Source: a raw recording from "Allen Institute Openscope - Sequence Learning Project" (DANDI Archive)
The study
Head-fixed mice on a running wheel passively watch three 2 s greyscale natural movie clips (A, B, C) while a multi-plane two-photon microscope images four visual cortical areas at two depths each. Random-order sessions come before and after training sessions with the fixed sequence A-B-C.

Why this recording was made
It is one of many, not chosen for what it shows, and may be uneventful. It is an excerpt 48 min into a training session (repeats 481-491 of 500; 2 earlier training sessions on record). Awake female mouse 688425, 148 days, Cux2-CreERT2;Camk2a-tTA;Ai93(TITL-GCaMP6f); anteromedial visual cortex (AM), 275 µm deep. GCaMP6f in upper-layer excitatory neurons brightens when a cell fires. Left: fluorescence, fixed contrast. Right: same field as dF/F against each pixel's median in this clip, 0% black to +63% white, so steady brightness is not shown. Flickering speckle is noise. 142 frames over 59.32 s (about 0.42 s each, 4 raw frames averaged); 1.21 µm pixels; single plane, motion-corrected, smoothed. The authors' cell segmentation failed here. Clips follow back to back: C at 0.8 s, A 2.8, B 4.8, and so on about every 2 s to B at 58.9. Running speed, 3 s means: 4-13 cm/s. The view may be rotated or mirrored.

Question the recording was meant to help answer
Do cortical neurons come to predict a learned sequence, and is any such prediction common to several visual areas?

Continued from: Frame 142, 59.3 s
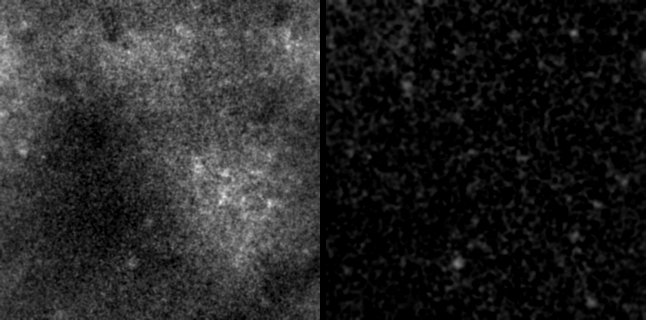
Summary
Excitatory neurons in upper-layer AM combine visual, recurrent and running-related input. GCaMP6f reports their spiking as calcium that rises quickly and clears over about a second. Only a few neurons were strongly active at once, and the active set changed within a second or two, but several cells kept their own place in the sequence with variable strength. An upper-corner neuron burst late in B at 0.0, 12.2, 18.5, 30.3, 42.1 and 48.4 s and was only faintly raised late in the other four B passes. The central cell fired 0.3–0.6 s into A at 3.4, 9.3, 21.5, 27.3, 33.2 and 45.4 s, and also late in B at 0.0, 18.5 and 24.4 s. A cell lateral to it fired late in five consecutive A passes (16.0–40.4 s). A cell beside the dim band burst in mid-C at 2.1, 14.3 and 56.0 s, and another often fired as B opened. Some clip changes recruited small groups (23.1, 25.2 s); others passed almost silently (55.1, 59.3 s).

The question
This movie alone does not answer whether AM neurons predict the sequence. It shows firing locked to a place in the sequence, which in a fixed order could reflect clip content or expectation. A random-order recording of the same mouse and plane, six days earlier and before training, helps: at the matching position the upper-corner cell fired late in ten of twelve B clips, whether grey, A, B or C followed, and the central cell fired early in all five A clips. So these two responses need no learned order; content drive explains them best, if the matched cells are the same. The best anticipation candidate was a pair of upper neurons rising at 26.5 s, before A. One had also begun late in C at 14.3 s, but neither burst clearly before later A clips, and late-C content would suffice. No clip was omitted here, running is known only coarsely, and with one plane of AM nothing can be said about other areas.

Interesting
1. The central cell answers two moments, A's opening and, less often, late B. It may respond to a feature shared by those frames. Fairly sure of its early-A timing (six of ten passes), less of late B (three of ten). Test with many segmented repeats and single frames of the clips.

2. Three close neighbours in the upper corner behave differently: one favours late B, the next fires late in some B passes (6.7, 24.4, 48.4 s) and in A (34.5, 51.3 s), and a third fired through much of 37.4–41.7 s. Neighbouring cells may receive different inputs. Sure that they are separate; less sure of the tuning of the last two. Test with segmented repeats in shuffled order.

3. A lateral-edge neuron fired around or within six of ten C passes (0.4–0.8, 8.0, 14.3, 25.2, 37.9, 48.8–50.1 s), once starting before C. A different neuron on that edge stayed saturated from 48.8 to 50.5 s, suggesting sustained spiking across the switch. C content, the transition or recurrent drive could act; moderate confidence in the timing, the cause is a guess. Test by presenting C after A or grey, with pupil and running records and electrophysiology.

